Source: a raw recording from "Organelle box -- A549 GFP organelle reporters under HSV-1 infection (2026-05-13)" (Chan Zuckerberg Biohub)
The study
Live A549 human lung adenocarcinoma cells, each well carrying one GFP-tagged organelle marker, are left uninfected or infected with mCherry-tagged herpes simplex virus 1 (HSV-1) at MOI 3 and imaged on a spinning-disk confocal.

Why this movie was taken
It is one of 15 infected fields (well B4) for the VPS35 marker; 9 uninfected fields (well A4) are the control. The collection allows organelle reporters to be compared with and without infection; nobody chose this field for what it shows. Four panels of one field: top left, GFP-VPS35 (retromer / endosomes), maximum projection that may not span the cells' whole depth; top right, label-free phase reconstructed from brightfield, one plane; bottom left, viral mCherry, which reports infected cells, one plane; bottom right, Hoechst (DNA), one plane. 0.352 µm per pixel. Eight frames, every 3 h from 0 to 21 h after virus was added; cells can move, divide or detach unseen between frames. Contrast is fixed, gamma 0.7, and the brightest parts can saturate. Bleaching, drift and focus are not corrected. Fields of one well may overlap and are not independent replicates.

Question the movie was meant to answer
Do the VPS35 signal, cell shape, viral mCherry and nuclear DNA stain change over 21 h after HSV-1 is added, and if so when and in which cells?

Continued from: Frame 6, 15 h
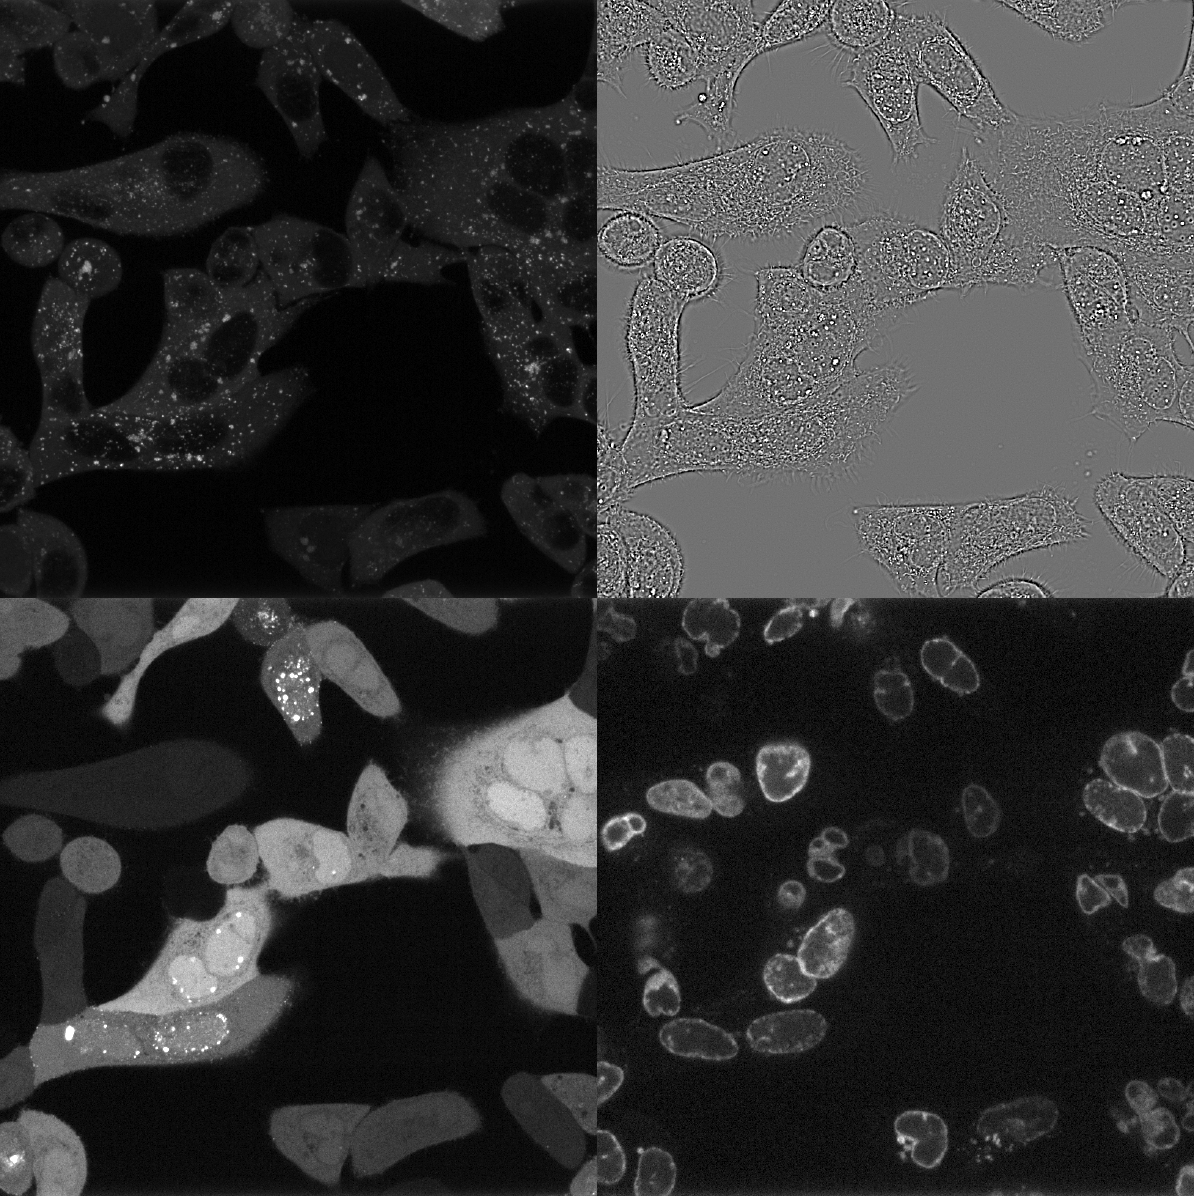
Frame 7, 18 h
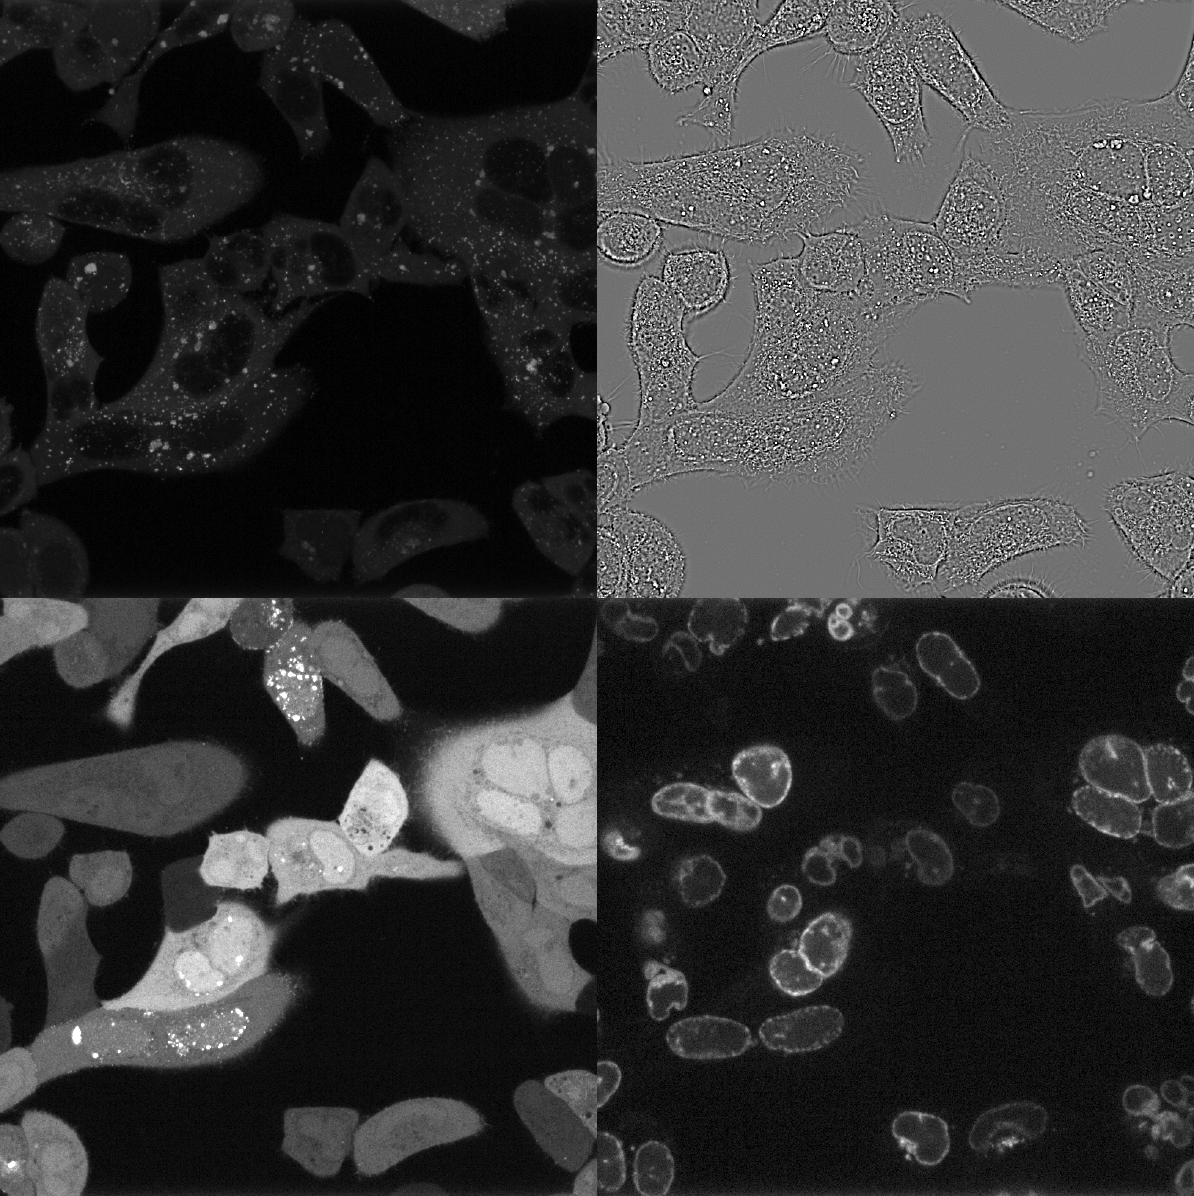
Infection is advancing in the cells that turned positive late, and viral protein is gathering outside more nuclei. In the upper-left flat body, mCherry brightens and the two elongated nuclei, whose chromatin had been fairly even, now have Hoechst rims and dark interior patches. Replication compartments are therefore probably forming there too, so shared cytoplasm alone no longer explains the signal. The small cell beside the upper fused body is now clearly but weakly positive.

The left elongated strip is resolved into a brighter and a dimmer part across a sharp diagonal border, so it is two touching cells whose cytoplasms do not mix. The triangular cell now far outshines the strip beside it across a similarly sharp boundary, so its own expression explains the 15 h brightening better than fusion. Infected contact therefore does not always lead to fusion.

In the speckled upper cell more foci lie outside the nucleus, and some now lie beside the nucleus of the central cell next to the triangular one. Cytoplasmic particles or aggregates remain possible.

Two rounded cells have become angular and partly spread, so rounding is still reversible. VPS35 stays punctate but dim, with one large mass in the re-spreading left cell, perhaps clustered endosomes.

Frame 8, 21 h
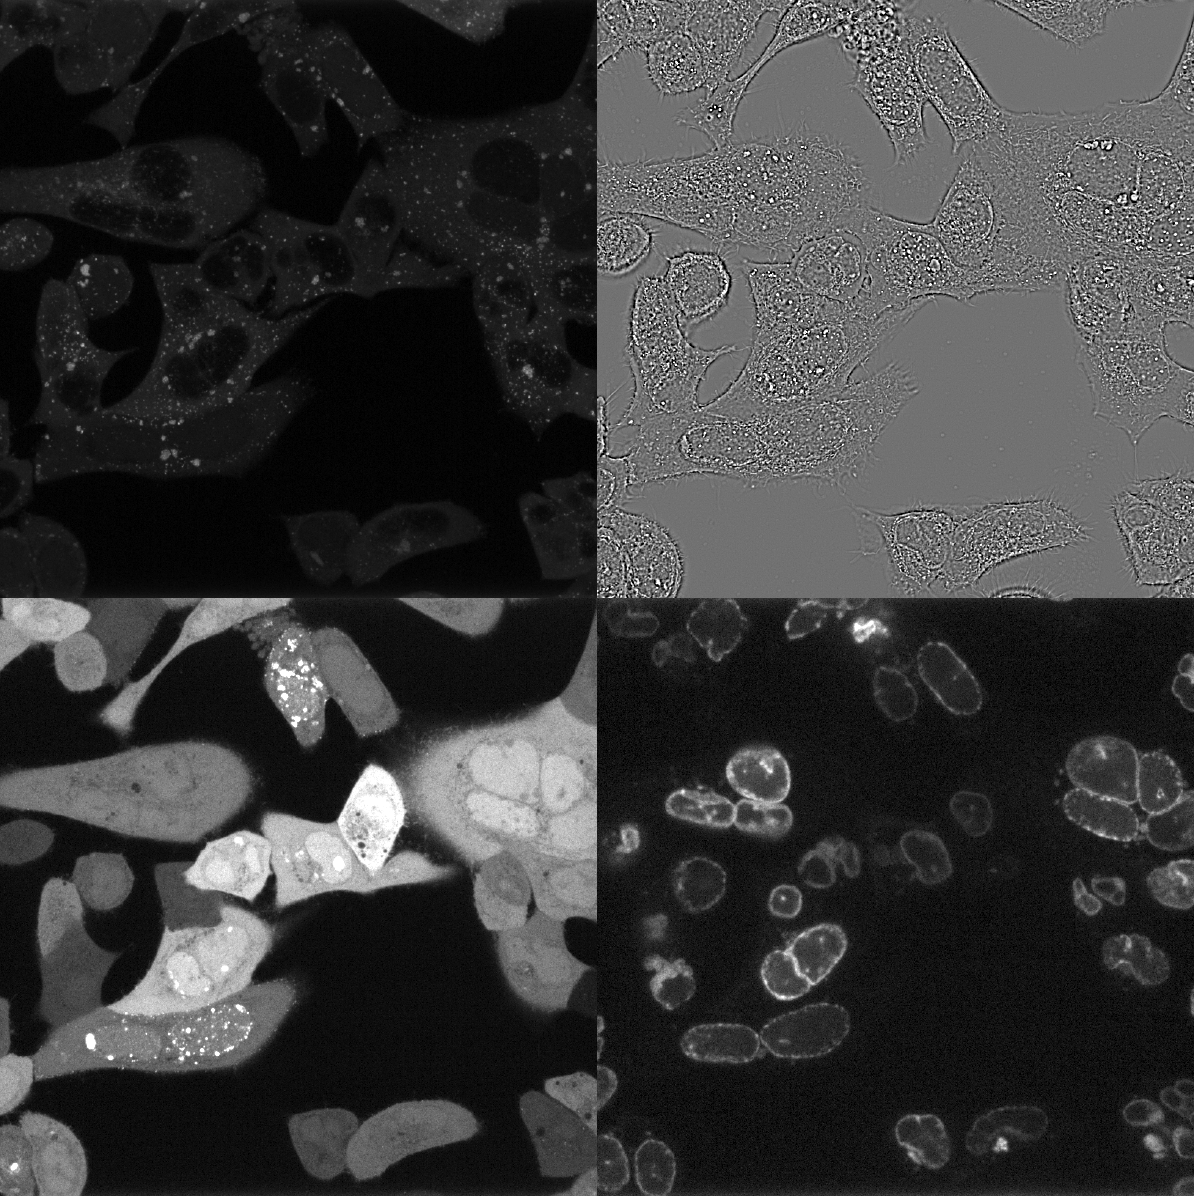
Infection has now probably killed a cell. The round, focus-bearing cell at the top breaks into a cluster of small, weakly mCherry-positive blebs, its ring-like nuclear pieces become one compact, bright Hoechst mass, and most of its foci are gone. Blebbing with chromatin condensation fits apoptosis-like death, perhaps because late infection overwhelmed the virus's anti-apoptotic proteins, though lysis cannot be excluded. Most other infected cells stay attached and keep making viral protein.

mCherry rises again in the upper-left flat body, while foci enlarge in the speckled upper cell and in and beside the nucleus of the central cell, so viral protein is still accumulating or assembling. The nucleus of the speckled cell's neighbour has swollen from about 250 to 400 µm² in section since 9 h, losing its constriction, as expected of a filling replication compartment; HSV-1 also enlarges nuclei in Vero cells (PMC6832731).

VPS35 puncta persist but thin in the lower fused and upper-left bodies, where roughly half or fewer of the 18 h puncta remain. Across the field about 21 remain per 1,000 µm², against 46–49 in uninfected fields, and cytosolic VPS35 has also dimmed more than in controls. Infection has therefore probably reduced endosomal and total retromer, perhaps because host protein synthesis is suppressed.

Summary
HSV-1 takes over A549 nuclei to express its genes and copy its DNA, while endosomal retromer, reported by GFP-VPS35, thins out. Viral mCherry showed no clear signal through 3 h and rose faintly in a minority of cells at 6 h. It was strong in many by 9–12 h and brightened late in others, such as the upper-left flat group, at 15–21 h. One nucleus had lost interior Hoechst and kept a rim by 3 h, others by 6 h and many by 9–12 h, probably because replication compartments displaced host chromatin. Cells retracted from 6 h; some rounded, and a few later re-spread. Neighbouring cells probably fused from 6 h. mCherry foci first stood out over nuclei at 9 h, then also outside them by 15 h, perhaps as viral protein assembled or aggregated. One focus-bearing cell blebbed with condensed DNA at 21 h, probably dying. VPS35 remained punctate but dimmed and lost over half its puncta, with clusters in some cells.

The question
Largely answered for this field, with uninfected well A4 as comparison. Viral mCherry changes clearly, filling about 35% of cell area by 9 h, 62% by 12 h and 94% by 21 h at one fixed threshold; it stays at background in controls. Hoechst rims start in one nucleus at 3 h and spread through positive cells, sometimes before mCherry is strong. At 18–21 h about 60–67% of measured nuclei have dim interiors, against 4–14% in three control fields. Overall Hoechst dimming by 3 h is shared with controls and is not viral. Cell shape changes by 6 h, when cells separate and narrow, but does not follow mCherry closely; coverage falls from 77% to 56% of the field by 21 h, whereas control sheets keep spreading. VPS35 puncta fall from about 49 to 21 per 1,000 µm² of cell (and to 24 in a second infected field), while controls stay near 46–49. Cytosolic VPS35 falls by about 56%, against 24–28% in controls, so bleaching explains only part. The decline begins by 6 h and is not clearly worse in mCherry-positive than mCherry-negative areas early on. Retraction, cell thickness and focus may contribute, and only one infected and one control well were compared.

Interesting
First, bodies with several nuclei enclosed by continuous mCherry suggest virus-driven fusion. Two pairs of cells with distinct borders at 3 h share one body and one mCherry level at 6 h, and their nuclei are then drawn together. Fusion is not inevitable, as the triangular cell and the two left elongated cells keep sharp borders. I am fairly confident, though overlap could mislead. Single changes in gK, gB or gD can make HSV-1 syncytial (PMC12499918), so sequencing this virus's glycoproteins, mixing two differently coloured cell populations and gB-blocking antibody would test this.

Second, foci do not follow total viral expression: the speckled upper cell fills with them, while the bright right-hand group has few or none (12–21 h). The pattern difference is clear, but its meaning is uncertain: assembly stage, aggregation or focal plane. Z-stacks, capsid staining and correlative electron microscopy would distinguish these.

Third, retraction and VPS35 thinning begin by 6 h even where mCherry is undetectable. Imaging stress alone is unlikely because uninfected wells imaged alike did neither. Early viral action before the tag is visible, signals from neighbours or components of the inoculum remain possible. Extra VPS35 reduces HSV-1 production and release in other work (PMC8066283), so its decline might favour the virus, but that is a guess. Mock inoculum, UV-inactivated virus, immediate-early protein staining and VPS35 blots would help.

